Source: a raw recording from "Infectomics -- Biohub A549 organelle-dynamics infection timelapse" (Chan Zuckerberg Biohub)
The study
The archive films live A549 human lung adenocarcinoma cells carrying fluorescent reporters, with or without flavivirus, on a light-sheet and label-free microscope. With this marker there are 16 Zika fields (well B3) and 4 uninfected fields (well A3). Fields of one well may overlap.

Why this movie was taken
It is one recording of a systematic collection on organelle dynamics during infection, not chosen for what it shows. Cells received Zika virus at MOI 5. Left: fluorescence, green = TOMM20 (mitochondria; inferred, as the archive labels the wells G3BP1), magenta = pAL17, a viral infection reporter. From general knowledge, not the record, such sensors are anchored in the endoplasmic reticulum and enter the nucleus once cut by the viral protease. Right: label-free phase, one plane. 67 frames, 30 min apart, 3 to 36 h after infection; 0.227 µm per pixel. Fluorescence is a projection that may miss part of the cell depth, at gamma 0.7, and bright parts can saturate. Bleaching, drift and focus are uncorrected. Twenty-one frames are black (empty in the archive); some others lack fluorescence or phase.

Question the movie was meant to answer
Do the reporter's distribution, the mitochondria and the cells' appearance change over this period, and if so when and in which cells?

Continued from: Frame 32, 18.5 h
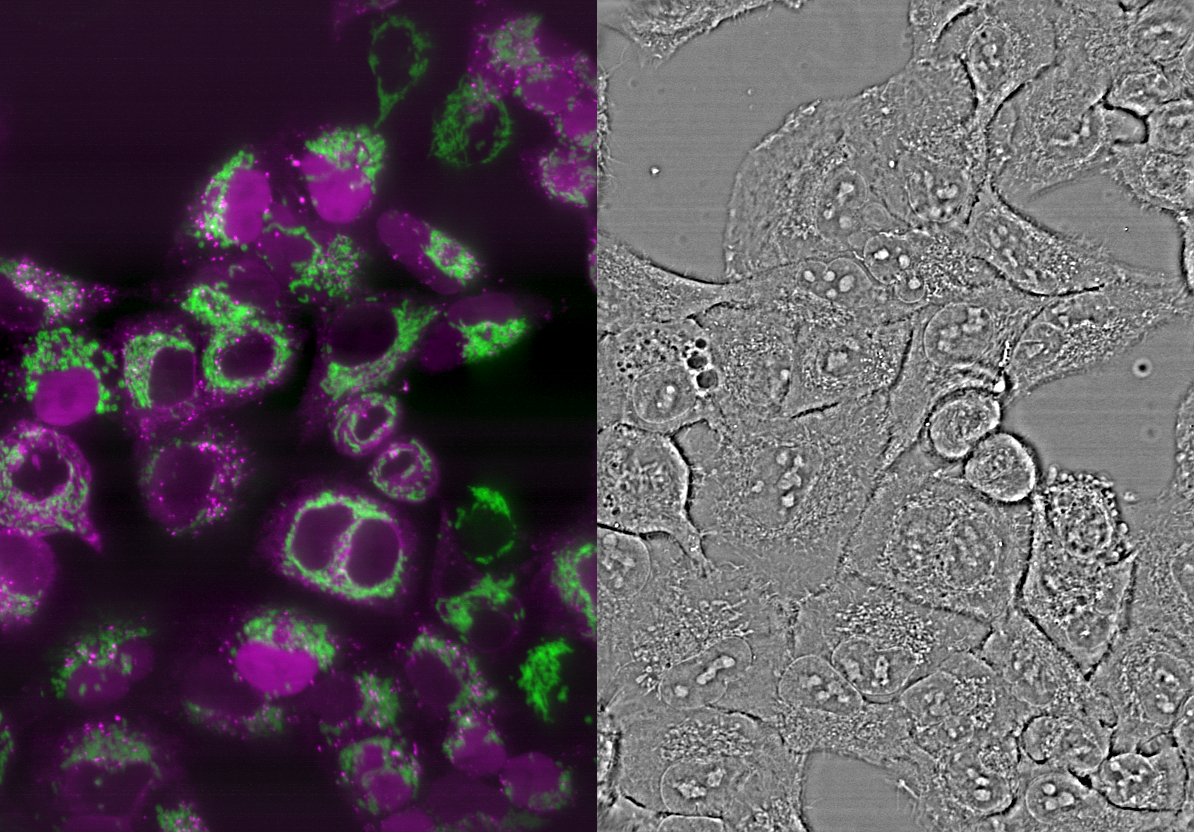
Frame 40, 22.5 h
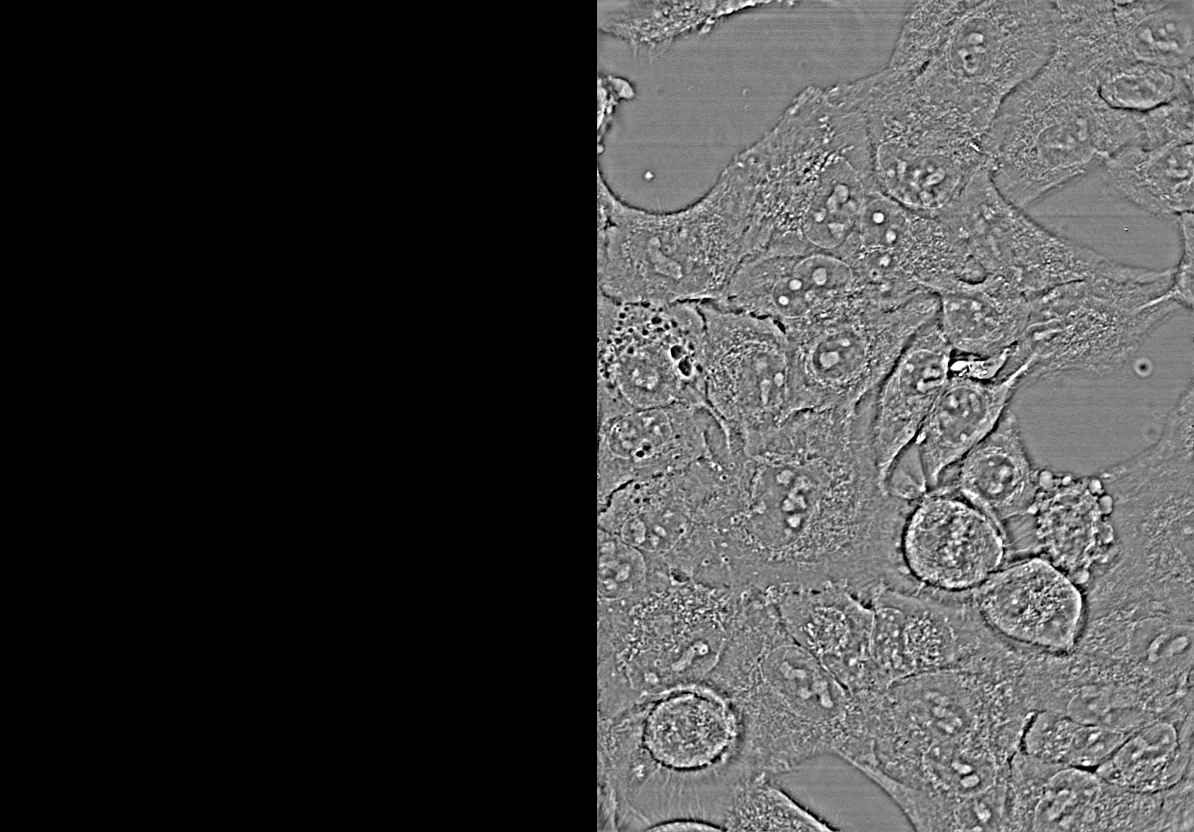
Several cells divide in this interval, including one with strong nuclear pAL17, so probable protease activity does not by itself stop the cell cycle. The bright cell below the close pair rounds and disperses its nuclear haze by 20.5 h, then is two cells at 21 h; both daughter nuclei are strongly filled at 22 h, as expected if soluble, already cleaved reporter is re-imported, though high expression remains possible. The contracting left-edge cell and the one above the earlier small daughters also divide by 20 to 20.5 h, with dim daughter nuclei.

The close pair rounds up as one cell by 22 h, strong evidence that it is binucleate and probably entering mitosis. A lower-left cell stays round from 20.5 h to 22.5 h, perhaps delayed in mitosis.

The vacuolated edge cell keeps its bright nucleus and short, rounded mitochondria to 22 h. One bright upper nucleus becomes indented, possibly pressed by perinuclear organelles. Without fluorescence at 22.5 h, later reporter changes are unknown.

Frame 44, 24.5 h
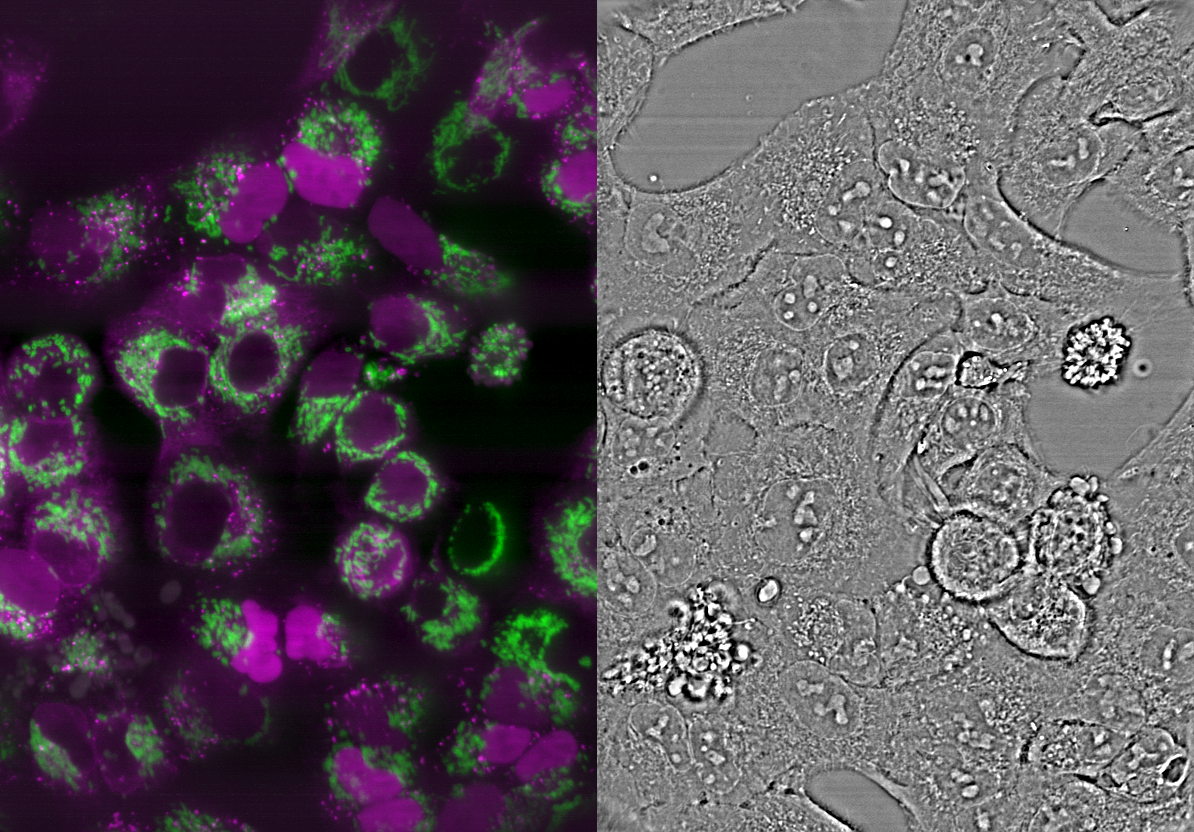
By 24.5 h probable Zika protease activity involves more of the patch, while cells divide or die individually. pAL17 fills many nuclei, including those at the upper patch edge, the daughters of the earlier bright cell and several cells lower down; three large central nuclei remain darker than their own cytoplasm, arguing against a general brightness shift. The vacuolated edge cell, one of the first filled, has rounded up with short, scattered mitochondria. Its nuclear pAL17 has dispersed to about a quarter of the 22 h level and its large vacuoles have given way to many small ones, as expected in mitosis. The bright daughters' nuclei are lobed, their mitochondria gathered on the notched side. In A549 cells, Zika replication vesicles collect on one side of the nucleus (PMC13288479), and such a mass could dent it, though recent division could contribute.

The lower-left rounded cell is replaced by two flat, dim nuclei, so its delay apparently ended in division. Just above them, a cell that was still spread with an intact nucleus at 22.5 h is now blebbed fragments with little TOMM20, so it has probably died. Its nuclear pAL17 had nearly doubled by 20 to 22 h; the weak reporter in its remains may reflect leakage. Another cell has collapsed into a blebbed ball in the gap, with clumped TOMM20. Infection may have contributed, but uninfected fields also hold blebbed remnants.

The close pair, rounded near the detached pair, has still not divided.

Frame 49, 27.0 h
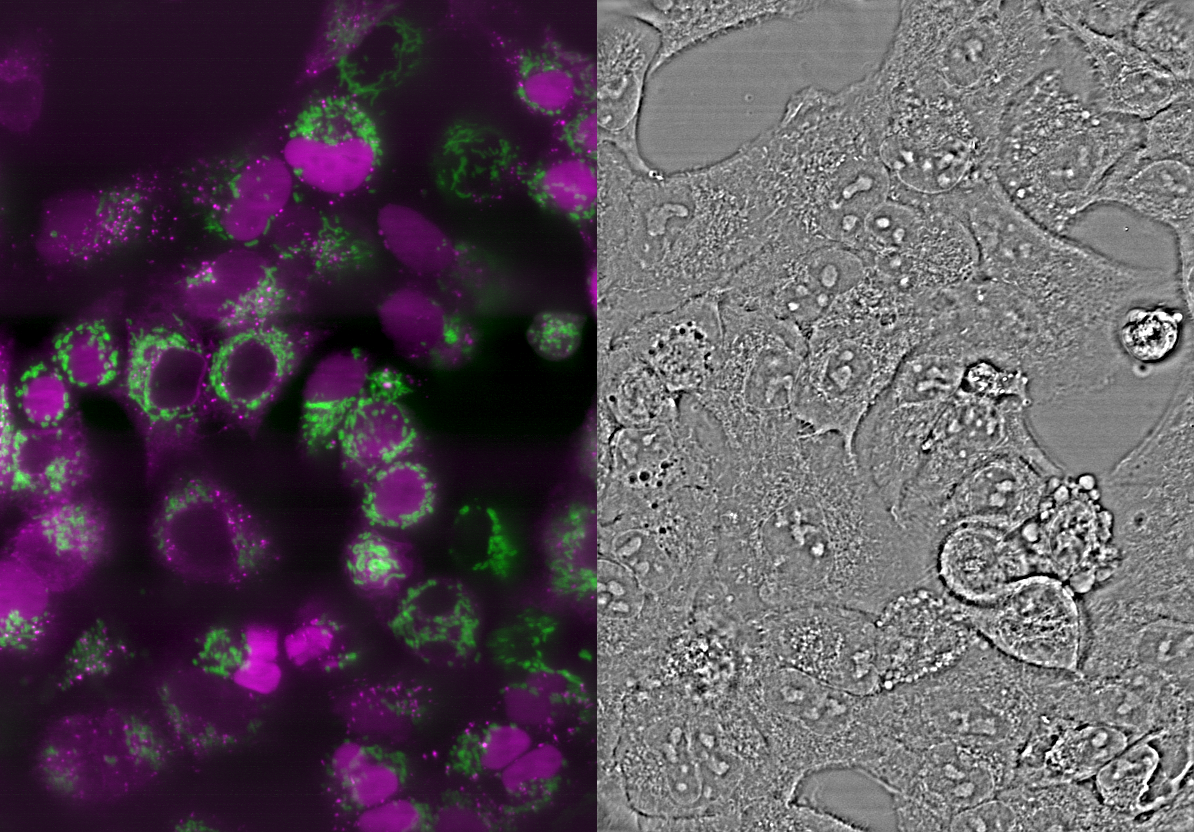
Probable Zika protease activity keeps spreading cell by cell, and filled cells now differ in fate. The vacuolated edge cell was indeed in mitosis: by 26.5 h two small cells share its vacuoles and short mitochondria, and by 27 h their nuclei have regained about the mother's pAL17 level or more. Refilling this fast is probably re-import of reporter that was already cleaved, not a new onset. Two cells above the detached pair, the daughters of the earlier division there, also gain nuclear pAL17, and the lower one's mitochondria become shorter and beadlike, while the three large central nuclei stay dark. General TOMM20 dimming at 27 h is probably uneven imaging.

Of the two bright daughters, one keeps its lobed nucleus, but the other's nucleus becomes irregular and shrinks from 26.5 h as its mitochondria dwindle and its margin beads. It may be dying, a candidate for virus-linked death.

The ball in the gap loses most blebs and compacts without spreading again, which favours death. At lower left no nucleus returns: the fragments have shrunk to a granular heap with a small TOMM20 clump, so that death reading stands. The rounded close pair shrinks without dividing, 5 h after rounding, whereas the bright cell divided within about 1 h. Prolonged mitosis or stress could explain this.

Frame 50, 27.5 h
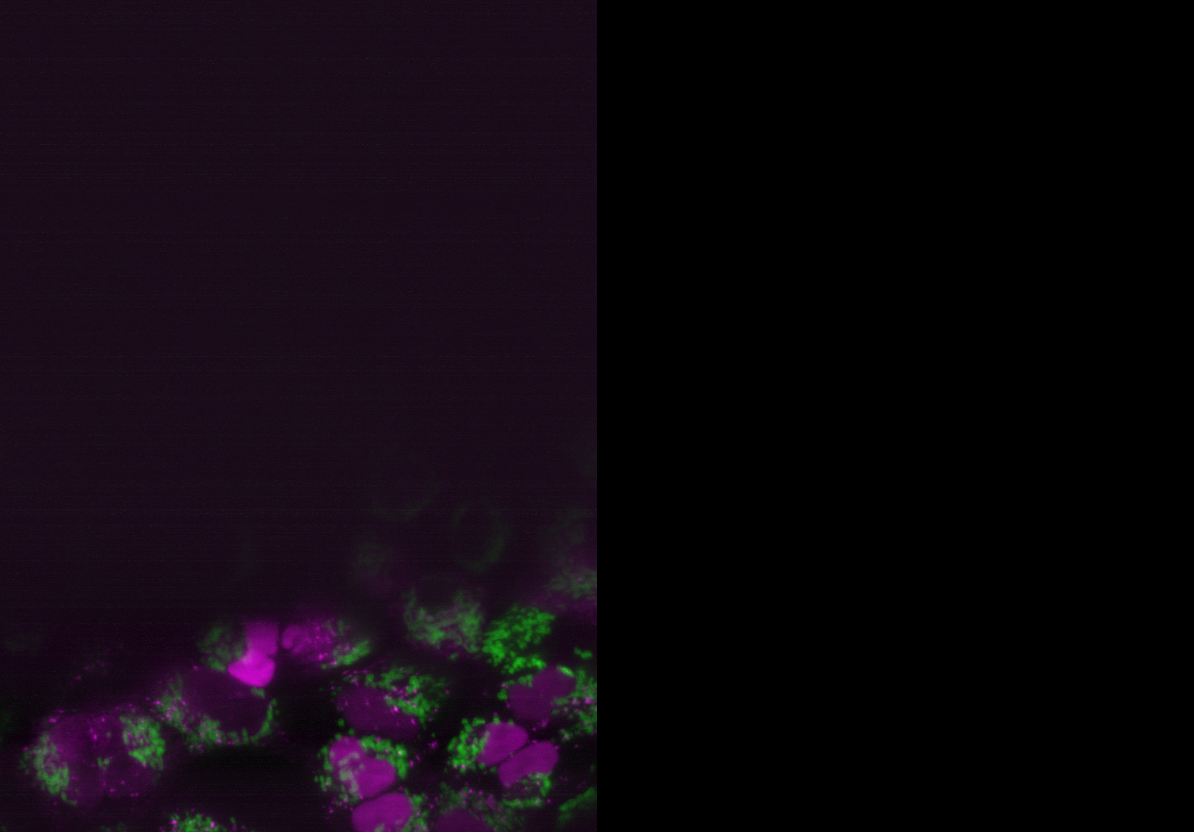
Probable Zika protease activity persists in the lower cells, the only ones this frame can assess: fluorescence is lost across the upper patch, almost certainly through imaging, so nothing there indicates death or lost reporter. pAL17 still fills the bright daughter's lobed nucleus and the adjoining nuclei at lower right, whereas the large nucleus below the bright daughter stays dim, so the cell-to-cell difference holds.

The suspected dying sister has not collapsed. Its pAL17 now divides into a smooth nuclear part and a speckled region, and TOMM20 is more extensive beside it than at 27 h. This weakens my reading that its mitochondria were dwindling; the 27 h dimming probably exaggerated the loss, although nuclear damage remains possible.

TOMM20 also returns in several lower cells, many with short, beadlike mitochondria. Fragmentation could accompany infection, but changed focus may contribute, and a half-hour rebound is more likely imaging than new mitochondria. Without phase, blebbing and rounding cannot be judged.

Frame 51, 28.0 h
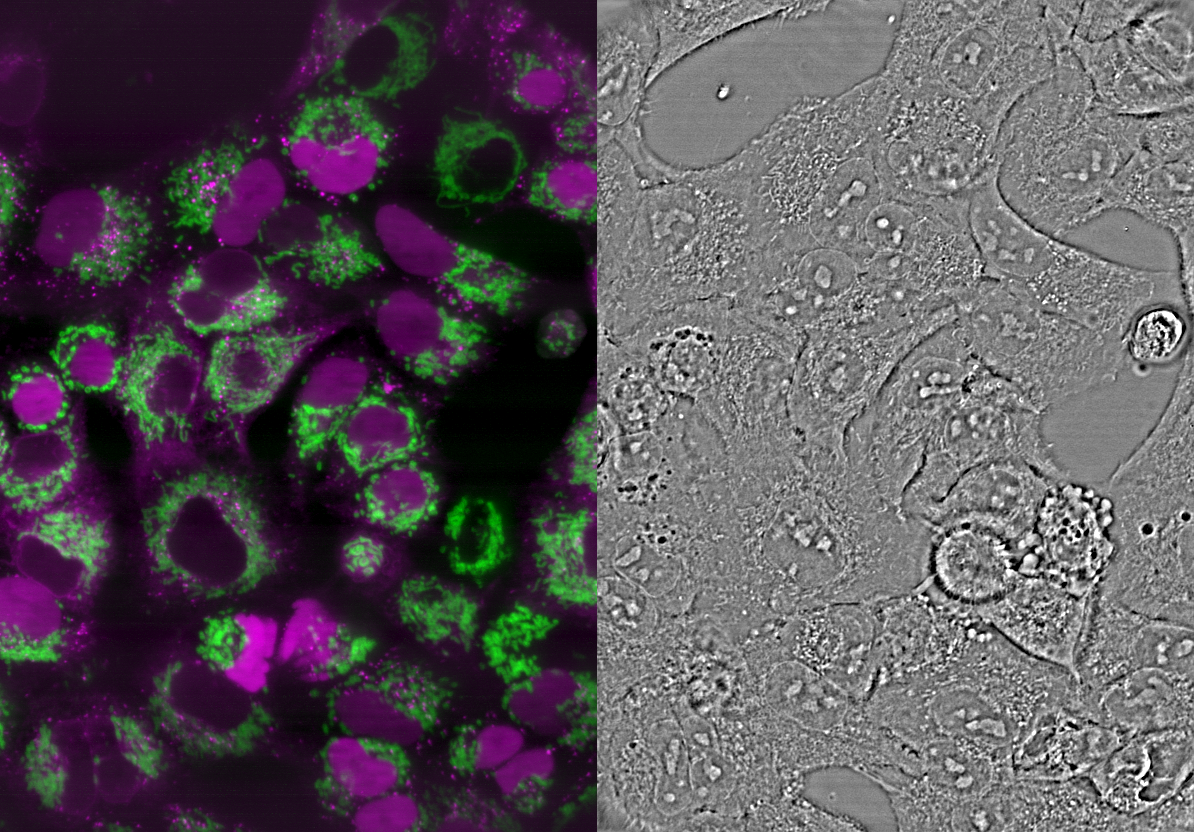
Probable Zika protease activity still divides this patch into two cell states, and the upper cells' blank fluorescence at 27.5 h is confirmed as imaging loss. pAL17 fills most upper nuclei, while the three large central ones stay dark inside long, threadlike TOMM20 networks. Some cells with filled nuclei, most clearly the two small vacuole-bearing daughters at left, instead have short, beadlike mitochondria. Zika fragments mitochondria in other cell types (PMC7785723), but mitochondria also shorten by these hours in uninfected fields, and many filled and dark cells here overlap in mitochondrial length. Fragmentation is therefore a possible viral effect only in the extreme cells, and rounding after division could contribute. Two upper TOMM20-positive cells have almost no pAL17 anywhere, so their infection status is unreadable.

The suspected dying sister keeps a smooth pAL17 area and clear mitochondria, and phase shows a flat, granular cell with only a few beads nearby, so I now doubt it is dying. Its sister's lobed nucleus still cups compact mitochondria, and an upper nucleus is hollowed the same way, probably by a perinuclear organelle mass. At lower left only a faint granular heap remains, almost without TOMM20, as expected of a dead cell's residue.

The rounded cell by the detached pair remains undivided, its TOMM20 now curled into small rings, which suggests stress. One of the pair is still blebbing.

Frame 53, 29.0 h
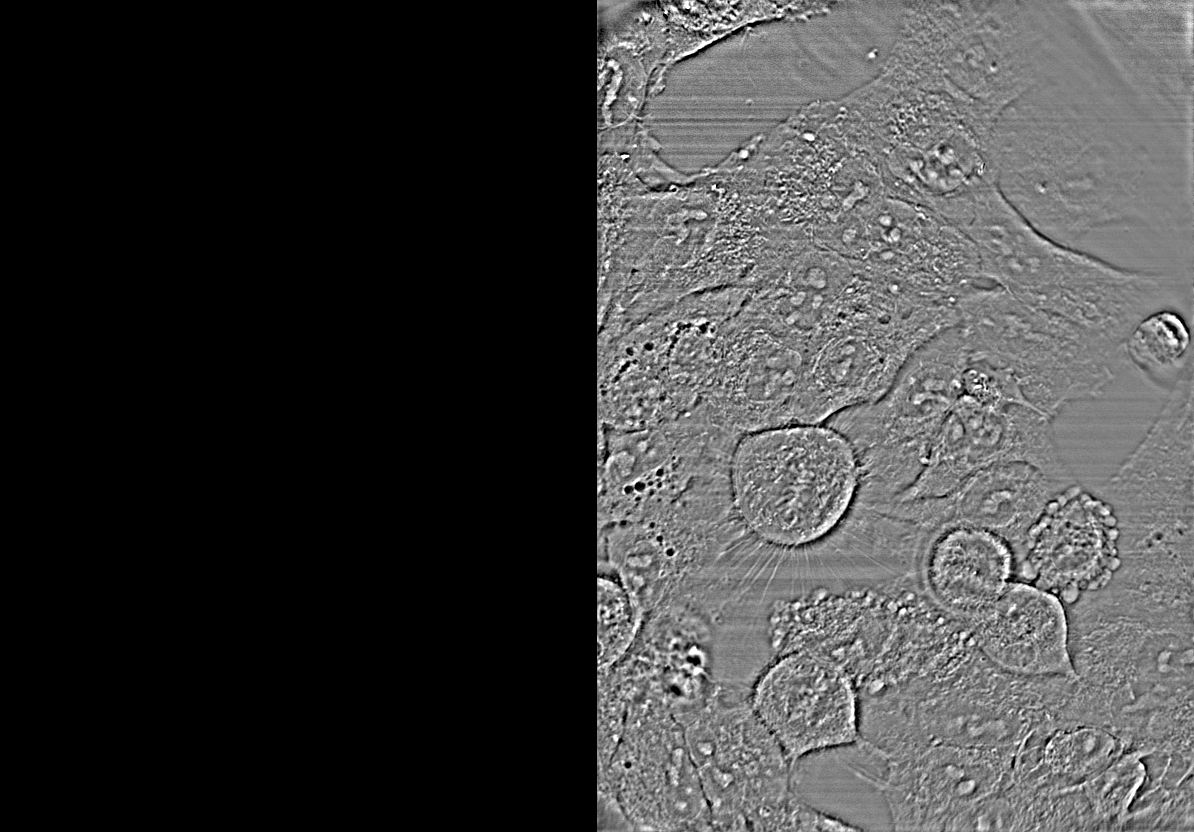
Several cells probably enter mitosis almost together, both with and without detectable Zika protease activity. The largest central cell still has a dark nucleus at 28.5 h, with pAL17 puncta newly gathered around it; by 29 h it is a tall dome trailing thin retraction fibres, as expected when cortical tension pulls in the body while adhesions remain. The dim-nucleus cell below the bright daughters rounds similarly. A left-edge cell loses its strong nuclear pAL17 haze by 28.5 h and is rounded by 29 h, fitting nuclear envelope breakdown. Chromosomes are unlabelled, so stress rounding cannot be excluded.

The bright daughters take another course: their region contracts and becomes bordered by blebs from 28.5 h, while their pAL17 masses crowd together and a small round piece lies apart. That revives my concern about death, which I had set aside too readily, although such blebbing reversed earlier in the detached pair. Without fluorescence at 29 h, their nuclei cannot be checked. The rounded cell by that pair remains undivided.

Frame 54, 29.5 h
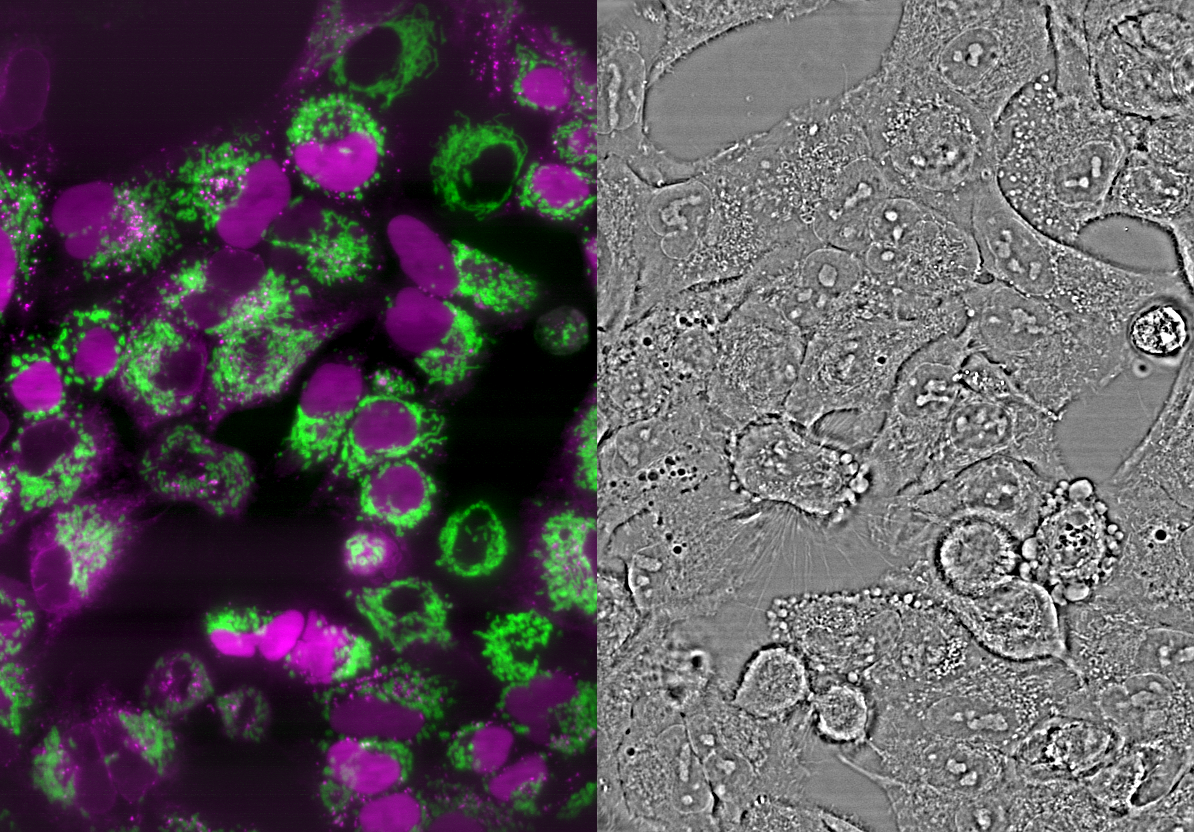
Two of the three suspected mitoses now look real. The dim-nucleus cell below the bright daughters has become two small, rounded cells, each with dim TOMM20 and no strong pAL17, so it divided within about 30 min. The tall central dome has elongated and blebs mainly at its ends, while its mitochondria surround a darker middle. This resembles anaphase, when the cortex relaxes at the poles, but no furrow or separated chromosomes are visible. The left-edge cell cannot be followed with confidence.

The bright daughters have not collapsed. pAL17 still fills three sharply bounded lobes, bright mitochondria persist at both ends and blebbing eases along part of the margin. Nuclear envelopes are therefore probably intact enough to retain reporter, making imminent death less likely, though the lobes could be deformed or fragmented nuclei.

The other two large central nuclei stay dark beside filled neighbours. The rounded cell near the detached pair remains undivided, its TOMM20 still curled into rings, which favours prolonged stress or arrest over ordinary mitosis.

